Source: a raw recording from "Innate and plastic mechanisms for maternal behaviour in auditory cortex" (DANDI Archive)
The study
Isolated mouse pups emit ultrasonic distress calls, and virgin females can come to retrieve them while co-housed with a mother and litter. The authors imaged excitatory or inhibitory neurons in female auditory cortex while playing pure tones, pup calls, or calls morphed faster or slower. 'Prototypical' calls have the most common interval between syllables.

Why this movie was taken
It is one of many recordings made to compare sound responses across stages of co-housing. Mouse NV41 (C57BL/6), a virgin female tested for retrieval every 12 h, was imaged in vivo by two-photon microscopy 24 h after she first retrieved pups. Prototypical calls were played, but sound times are not stored. The single grey panel shows a calcium indicator (type not recorded) in inhibitory neurons; a cell brightens as calcium rises with firing. The clip is an excerpt (raw frames 469-702 of 1220): 230 frames over 58.62 s, about 0.26 s apart. A 5-frame (1.3 s) running mean and spatial smoothing blur fast changes; fine flicker is photon noise. Motion and bleaching are uncorrected, contrast is fixed, the scale is unknown, and the view may be rotated or mirrored. The excerpt was not chosen for its content and may be uneventful.

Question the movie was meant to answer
Do inhibitory neurons in auditory cortex change their activity while pup calls are played at this stage, and which cells?

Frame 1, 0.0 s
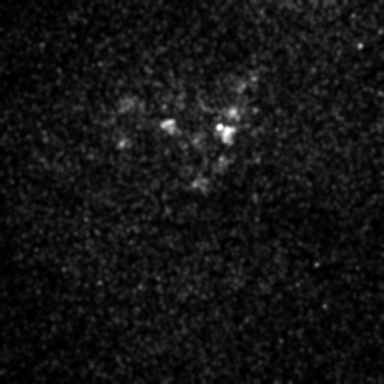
The inhibitory neurons of auditory cortex release GABA onto excitatory cells and onto each other, so they help set how strongly, and with what timing, the circuit answers a sound. In other studies of mouse cortex they make up roughly a tenth to a fifth of neurons, which fits the sparse labelling here: about ten recognisable cells or cell fragments, clustered together in otherwise dark tissue. When such a cell fires, calcium enters through voltage-gated channels, binds the indicator and brightens it within a fraction of a second; the signal then fades over a second or so as calcium is pumped out. The recording asks whether prototypical pup calls shift this firing in a female who began retrieving pups a day ago, and in which cells.

At this moment two places stand out: a wedge-shaped cell touching a small, compact round body, and a second cell some distance to one side. Dimmer cells surround them, and a thin curved process, probably a dendrite, runs toward the cell just above the bright pair. One frame cannot separate firing from heavy indicator expression or high resting calcium, so the bright cells may be active or simply well filled, and the dim ones may be silent or slightly out of focus.

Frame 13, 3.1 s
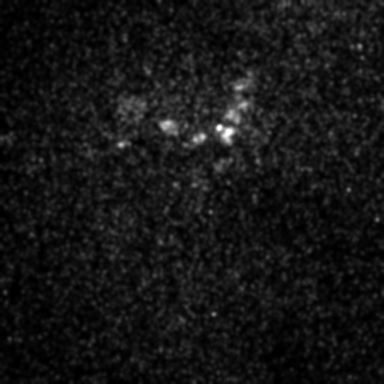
The inhibitory cells do not change together over these three seconds, so nothing here looks like one shared response to a call. The lowest cell of the cluster fades to near background, mostly within the first two seconds, about the pace at which calcium is cleared after a burst of firing. The small cell between the two brightest places goes the other way, becoming clearly brighter by the end, as a cell would if it began to fire more. The cell just above the bright pair strengthens by about 1.5 s and then weakens, while a patch beside it appears. The wedge-shaped cell and its round neighbour stay bright throughout, which suits steady firing or strong indicator filling.

A small shift in depth is a serious alternative: the pair holds its position, but the thin process has disappeared and several cells have changed outline, as if the focal plane now cuts them differently. The rises and falls are therefore only tentatively activity.

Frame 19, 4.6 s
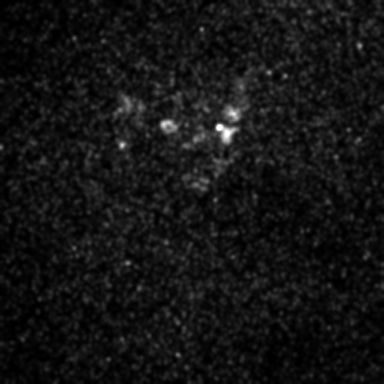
The inhibitory cells again change in different directions, and this time their outlines change too, which strengthens the case for a small shift in depth over a shared response to a call. The small cell between the two brightest places, which had just brightened, holds until about 3.8 s and then fades almost to background by 4.6 s. Calcium clearance after a brief burst could produce that, so a short bout of firing remains possible.

Meanwhile the cell above the bright pair becomes rounder and brighter, while the patches beside and beyond it fade. Faint structure returns low in the cluster, near where the lowest cell had dimmed. The bright cell off to one side now shows a rim around a darker centre, probably its nucleus, since many calcium indicators are kept out of the nucleus; the focal plane would then be cutting through its middle. The wedge-shaped cell sharpens into a Y, perhaps showing the bases of its dendrites, and it and its round neighbour stay bright.

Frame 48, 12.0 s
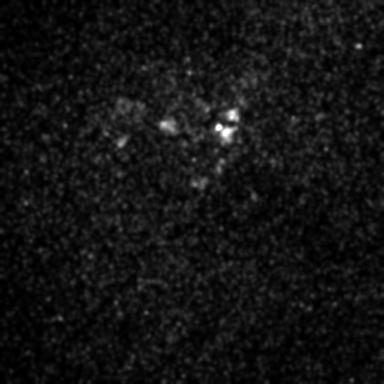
The inhibitory cells hold a mostly steady pattern for these seven seconds, with no rise shared across the group. The wedge-shaped cell and its round neighbour stay within about a tenth of their usual brightness, while the cell above them gains about a quarter from 9 s onward. Calcium from a single burst would largely have cleared in that time, so the steady cells are either firing tonically, as some cortical interneurons do in other recordings, or simply hold a lot of indicator or resting calcium.

The lowest cell climbs back to its opening brightness by about 8.7 s, so its earlier fade was temporary. The small cell between the two brightest places shows a weak rise from about 7 to 9 s, no more than a third the size of its brightening near 3 s; a few spikes could do this, but it is only just clear of the flicker. The faint process beyond the upper cell comes and goes, probably with small shifts in depth.

The cell off to one side shows only part of its rim now, so its dark centre is probably, but not certainly, its nucleus. Without sound times, this steadiness cannot show whether a call was played and ignored.

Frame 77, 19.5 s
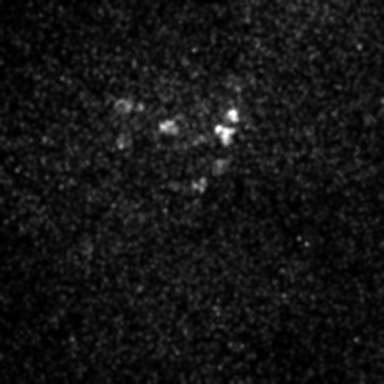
The inhibitory neurons still show no shared rise, and the changes in this interval stay within individual cells. The clearest is in the lower outlying cell, which loses about half its signal between 16 and 18 s while the tissue holds its sideways position and the bright cells stay bright. Reduced firing after a more active spell could do this, though a small change in depth would look the same.

The cell just below the bright pair brightens by about two-thirds near 13.6 s and falls back within two seconds, and the small cell between the two brightest places is raised from about 14.6 to 16.9 s. Both are weaker than the small cell's rise near 3 s but outlast the averaging window, so a few spikes in each are possible; they are not simultaneous. The lowest cell is a little clearer from about 17 s, as slightly higher calcium or a better-centred focal plane would make it.

The cell above the bright pair dims near 14.6 s and recovers by 15.9 s. A faint process shows beyond it during the dip, and the cell off to one side looks ring-like, so a passing shift in depth explains this better than a pause in firing. The wedge-shaped cell and its round neighbour stay bright throughout. Nothing here can be tied to a call.

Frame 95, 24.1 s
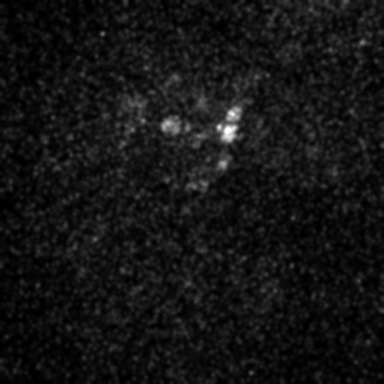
The tissue seems to move through the focal plane here, and no inhibitory cell gives a convincing calcium response of its own. Between 23.3 and 24.1 s the cell off to one side spreads from a compact patch into a larger, rounder, less intense disc, as if the plane now cuts a wider part of its cell body. Together with it, the wedge-shaped cell becomes more rounded, its round neighbour shrinks and dims, and the cell above them lengthens and weakens. These cells also shift slightly the same way, which points to brain movement, because a call response would change brightness without moving cells.

The cell just below the bright pair gains a brighter spot at the end. A few spikes could do that, but its timing with the shift makes refocusing likelier. The lower outlying cell partly recovers by 21.5 s, then loses about half its signal by 23.8 s; the steepest loss comes as the tissue moves, so refocusing is the likelier cause. The upper outlying cell fades more gently. The small cell between the two brightest places rises weakly near 21.5 s and is back near background by 23 s, before the shift, so a spike or two are possible there.

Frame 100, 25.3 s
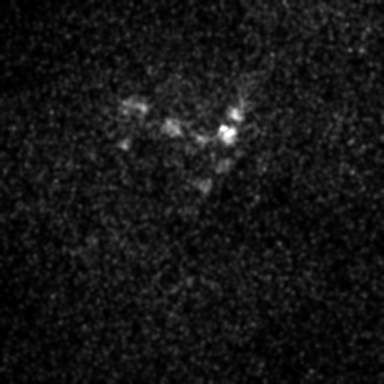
The tissue is probably moving back through the focal plane, partly undoing the shift at 24 s, and a shared response to a call remains unlikely because the inhibitory cells change in opposite directions and alter their outlines together. The cell off to one side loses its round disc shape and dims, and the cell above the bright pair becomes smaller while a faint process, probably a dendrite, reappears beyond it. The round neighbour becomes distinct again against the wedge-shaped cell, while the cell just below the pair loses its brighter spot, which supports refocusing over spikes there.

The small cell between the two brightest places rises from about 24.6 s and stays visible, and two outlying cells on the far side brighten over the same second. Firing in these three cells is possible, but their timing with the shape changes makes refocusing at least as likely. The outlying cells' recovery also favours drift over falling calcium for their earlier fade.

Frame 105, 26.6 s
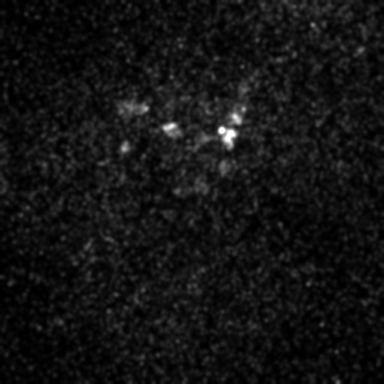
The tissue comes to rest again after the movement at 24 s, and the inhibitory cells change in shape more than in shared brightness, so a common response to a call remains unlikely. The wedge-shaped cell regains the Y outline it had near 4.6 s, and its round neighbour separates cleanly from it, so the depth may be similar to then. The cells have nevertheless settled about a fifth of a cell width away from where they lay before the movement, so the same tissue is not exactly back in view. The cell off to one side contracts from a diffuse patch into a smaller, brighter one from about 25.9 s. Some firing there is possible, but sharper focus would produce the same change.

The small cell between these two loses its bright spot, leaving a faint strand that reaches the wedge-shaped cell. What I called a small cell may therefore be partly a dendrite, perhaps belonging to the wedge-shaped cell, which makes its rise near 25 s weaker evidence of separate firing. The lowest cell shows a thin sideways extension from 25.9 to 26.4 s, then fades, as a process slipping through the plane would.

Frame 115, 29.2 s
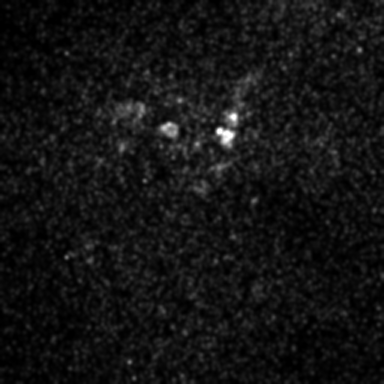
The inhibitory neurons again change outline more than shared brightness, so slow drift in depth remains a better explanation than a common response to a call. Between about 27.4 and 28.4 s the wedge-shaped cell loses its Y outline and becomes more compact, and the cell off to one side fills out into a rounder body with a slightly dim centre by 29.2 s. That centre could be its nucleus, but the form is too brief to be sure. The main cells also shift slightly the same way, as moving tissue would.

The strand reaching the bright pair is clearest near 27.1 s and breaks up by about 28.4 s, while the process beyond the upper cell becomes easier to follow. Different dendrites are probably entering and leaving the plane. The lower of the two outlying cells fades gradually; falling calcium could do this, but the other outlying cell spreads and softens at the same time, which favours drift. The bright pair and upper cell stay bright.

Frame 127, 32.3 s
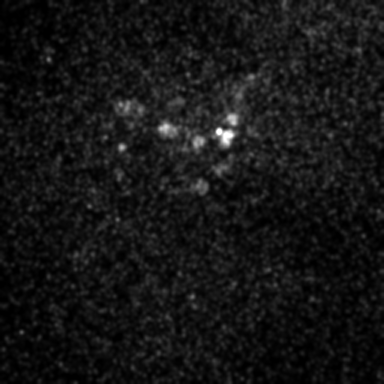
The small inhibitory cell between the two brightest places is the best candidate for firing in this interval. It emerges from near background at about 31.2 s and brightens over the next second into a compact round body. The wedge-shaped cell and its round neighbour barely change over that second, so a few spikes raising its calcium are plausible. A dark gap now separates it from the wedge-shaped cell, so my suggestion at 26.6 s that it was partly that cell's dendrite looks less likely.

Refocusing still competes, because the cell off to one side changes outline, the upper cell weakens slightly and the lowest cell becomes rounder as the small cell appears. The lower outlying cell had already sharpened into a compact spot by about 30.7 s and stays visible, which modest firing or better focus could explain. These rises are staggered and not shared by the bright pair, so they do not show a common response to a call.

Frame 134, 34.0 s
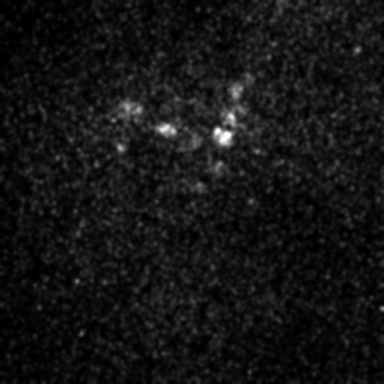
The strongest proportional change of this interval lies beyond the upper cell, where the faint process brightens about fourfold between 32.3 and 33.8 s and gathers into a rounded patch. A burst of firing filling a thick dendrite or another cell body with calcium could do that; a structure sliding into the focal plane could too, and its change of outline makes this at least as likely.

The small inhibitory cell between the two brightest places meanwhile completes a rise and fall. It holds until about 32.8 s, then sinks to a faint, diffuse patch by 34.0 s. Together with its appearance from 31.2 s, this is about the time course expected of a few spikes followed by calcium clearance. The pace is weak evidence, though, because the 1.3 s averaging would turn a sudden refocus into a similar ramp.

Its fall also coincides with changes across the group, so a shift in depth at about 33 s may have caused much of it. The lowest cell loses about half its signal, the upper cell stretches and weakens, the round neighbour blends into the wedge-shaped cell, and the outlying upper cell divides into two spots, perhaps two neighbouring cells. With some cells gaining and others losing signal, no shared call response is evident.

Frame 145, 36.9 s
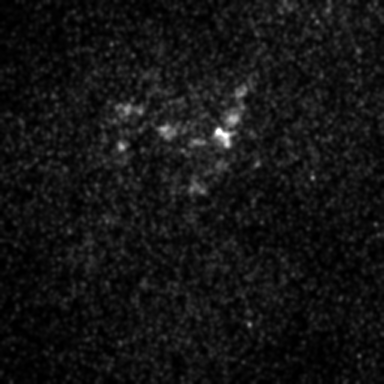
The cell off to one side is the best candidate for a change in calcium here. It stays bright and compact until about 35 s, then loses about a third of its signal and becomes a diffuse patch by 36.9 s, a pace that calcium clearance after reduced firing could produce. The wedge-shaped cell regains its Y outline over the same period, so the focal plane is moving too. When that outline appeared near 26.6 s, however, the side cell was small and bright; if the depths match, its dimness now may partly reflect lower calcium.

Elsewhere refocusing explains more. The upper outlying cell forms an arc from about 35.1 to 35.8 s, perhaps cytoplasm around its nucleus, then breaks up. The cell below the bright pair lengthens and fades, while the small cell between the two brightest places returns only as a faint streak. The rounded patch beyond the upper cell falls to about half its peak near 35.3 s, then gathers again into a compact, slightly oblong patch by 36.9 s, with a faint link toward the upper cell. It could be another cell body or a thick dendrite, and the frames do not decide between them. No shared call response appears.

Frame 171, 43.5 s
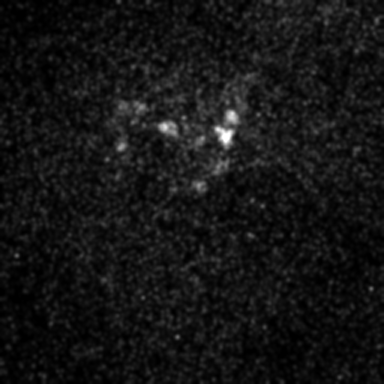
The small inhibitory cell between the two brightest places again gives the clearest brief signal. It more than doubles, from a faint streak to a compact body by 37.9 s, and is mostly gone by 39.2 s. A few spikes are plausible, and the repeated appearances since 3 s could be sporadic firing. The bright pair keeps its brightness during the rise, but the cell off to one side changes from a diffuse patch toward a ring and the lowest cell becomes more compact, so brief refocusing would fit too.

The side cell, dimmest near 37.5 s, forms a bright arc by 39.2 s and fills in, but it recovers only partly until about 43 s. The change of shape favours a different depth over higher calcium. The lower outlying cell rises by about 70% and falls again around 39.7 s; the tissue is also displaced then, so firing and refocusing both remain possible. The upper cell becomes rounder and brighter from about 40 s while the strand beyond it fades, and the cell just below the bright pair grows rounder and brighter from about 40 s.

In the last second the main cells shift together again, the wedge-shaped cell brightens and its round neighbour merges with it, as another movement of the tissue would produce. The changes are staggered, so they show no shared call response.

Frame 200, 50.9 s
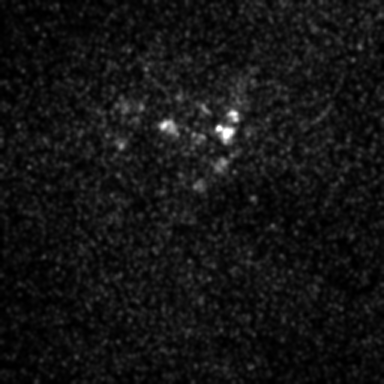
The inhibitory neurons finish another shift in the first second and then mostly hold steady, and no rise is shared across the group as a common call response would require. The cell just below the bright pair is the main exception: it brightens as the tissue settles by 44.5 s and then stays about 40% brighter than when the tissue lay in the same sideways position before 23 s. It now stands at about twice its level near 40 s. A slow rise in calcium with more frequent firing could do this, but so could a lasting change in depth. The side cell also brightens by 44.5 s and stays about a fifth above its earlier level, with the same two explanations.

The wedge-shaped and upper cells stay bright, changing mainly in outline. The round neighbour separates from the wedge-shaped cell by about 46 s as a distinct body, though a little dimmer than early in the clip, which suits a different depth better than new firing.

The lowest cell stretches sideways from about 46.1 to 48.4 s, then returns to a dim, compact patch. It showed a similar extension near 26 s, so this is probably one of its dendrites crossing the focal plane again, though a neighbouring process could look the same. The upper outlying cell fades gradually after about 47 s; lower calcium is possible, but drift is as likely. The small cell between the two brightest places shows only weak flecks, so its possible firing near 38 s has not clearly recurred.

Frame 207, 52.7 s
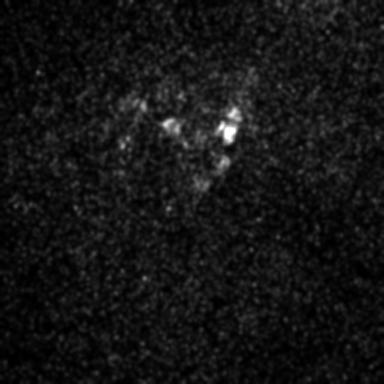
The tissue probably slips through the focal plane again, and the inhibitory neurons give no shared calcium rise that would suggest a common response to a call. Most of the change falls between about 51.7 and 52.2 s, when several cells change outline together and the main ones shift slightly the same way. The wedge-shaped cell lengthens while its round neighbour becomes a short streak against it. This supports the earlier view that the neighbour's distinctness since 46 s depended on depth rather than new firing.

Over the same step, the cell off to one side loses some brightness and takes on a broader, angular form, the lowest cell spreads into a diffuse patch, and a short process between the side and upper cells disappears, probably a dendrite leaving the plane. The cell just below the bright pair gains about a quarter and becomes more compact. A few spikes could do that, but its timing favours refocusing. The half of the upper outlying cell nearer the side cell brightens by well over half from 50.9 s, with much of that gain before the main slip, while its other half does not, so it may be a separate cell whose firing has picked up, or one tilting into focus. The small cell between the two brightest places remains a faint haze, with no clear sign of renewed firing.

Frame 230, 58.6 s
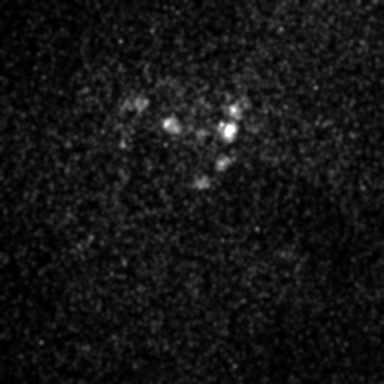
Two dimmer inhibitory cells brighten for several seconds here, but better focus explains them at least as well as firing. The cell just below the bright pair keeps climbing until about 56.3 s, reaching about three times its level near 40 s, then falls by about a fifth. The half of the upper outlying cell nearer the side cell gathers from a diffuse patch into a compact body by 54.8 s, stays distinct to 57.6 s and softens by 58.6 s, while the other half stays faint, so these may be two neighbouring cells. When the tissue was displaced the same way near 24 s, these two cells were much dimmer although the wedge-shaped and upper cells were about as bright. Sideways movement alone therefore does not explain their rise; a different depth or raised calcium must contribute.

Both look ring-like near 55.8 s, and the side cell shows a dim centre near 54.8 s. Several cells were probably being cut through their middles, with indicator in the cytoplasm around a darker nucleus, which favours refocusing and fits the rim seen in the side cell earlier.

The lowest cell brightens into a rounder body only by 57.6 s, as the other two weaken; modest firing or a tilted shift in depth could cause this. The wedge-shaped and upper cells stay bright, and the small cell between the two brightest places remains faint. Across this clip, no shared rise stands out. Individual cells may have fired, but without sound times and motion correction, none can be identified as call-responsive or unresponsive.

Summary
Inhibitory neurons of auditory cortex release GABA onto excitatory cells and onto each other, shaping how strongly and when the circuit answers sound. Firing admits calcium, which brightens the indicator. Throughout these 58.6 s, the wedge-shaped cell, the upper cell and, less steadily, the side cell stayed bright, reflecting either tonic firing or heavy indicator filling. Dimmer cells varied individually. The small cell between the two brightest places rose two- to threefold near 3.3, 32.5 and 37.9 s, with weaker rises near 8, 15.6, 21.5 and 25.3 s, perhaps with a few spikes each time. A patch beyond the upper cell brightened about fourfold by 33.8 s and fell within about two seconds. The cell just below the bright pair climbed slowly, roughly tripling from 40 to 56 s. The side cell dimmed by about 37.5 s and recovered mainly between 43 and 44.5 s. The lowest cell faded in the first three seconds, was back by 8.7 s and was brightest near 58 s. Many changes came with altered outlines and joint displacements, notably at 23.3–26.6, 42.5–44.5 and from 51.7 s, so moving tissue probably caused much of the variation. The cells were steadiest from 4.6 to 12 s. The cells rose together no more than independent cells would by chance.

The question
The movie does not answer whether inhibitory neurons change their activity during pup calls, because sound times are missing. It partly shows which cells might change at all. The small cell is the best candidate (3.3, 32.5 and 37.9 s), followed by the patch beyond the upper cell (33.8 s), the cell just below the bright pair (40–56 s), the lower outlying cell (39.7 s) and the side cell (dim at 37.5 s, bright at 44.5 s). Each change could also be refocusing. A brief rise of about a fifth or more shared by all these cells should have stood out, but one of a tenth could have been missed. The same comparison does find shared rises in a recording from another mouse at this stage, and in this mouse before co-housing one cell rose about fourfold for several seconds in place; no whole cell body here gives so clear an event. The absence of a shared rise therefore argues only against a large, synchronous response within this excerpt. In awake rat auditory cortex, a sound typically drives high firing in fewer than 5% of neurons at any instant (PMC2214813), so responses in one or two cells would be no surprise. Brief, weak or suppressive responses could be hidden by averaging, noise and motion, so no cell can be called responsive or unresponsive.

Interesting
1. The small cell appeared repeatedly while the bright pair changed little, especially from 31.2 to 32.5 s, when the pair's outline was also stable. It may fire sporadically and independently of its neighbours. My confidence is low; motion-corrected traces with a calcium-insensitive marker, aligned to call times, would test this.

2. The wedge-shaped and upper cells stayed bright throughout, whereas others were dim. They could be a tonically active interneuron subtype, or simply overfilled with indicator. In awake rat auditory cortex, the few neurons with high spontaneous rates were possibly interneurons (PMC2214813). That these cells stay bright is clear; the cause is not. Cell-attached recording with subtype labelling, such as parvalbumin or somatostatin, would separate these.

3. The cell just below the bright pair brightened over about 16 s, much slower than a single burst, and sideways movement alone does not account for it. Slowly rising firing or slow drift in depth would each fit, and its ring-like outline at the peak favours depth. A reference depth stack or a second, calcium-insensitive label would decide.

4. The wedge-shaped cell and its round neighbour remained side by side, separating and merging as depth changed. They could be two touching interneurons, or one cell and its thick dendrite. If two, they might be coupled by gap junctions, which linked 21% of tested interneuron pairs in slices of young mouse somatosensory cortex (PMC5511827). I am unsure which. A depth stack would show the anatomy, and paired recording would test coupling.

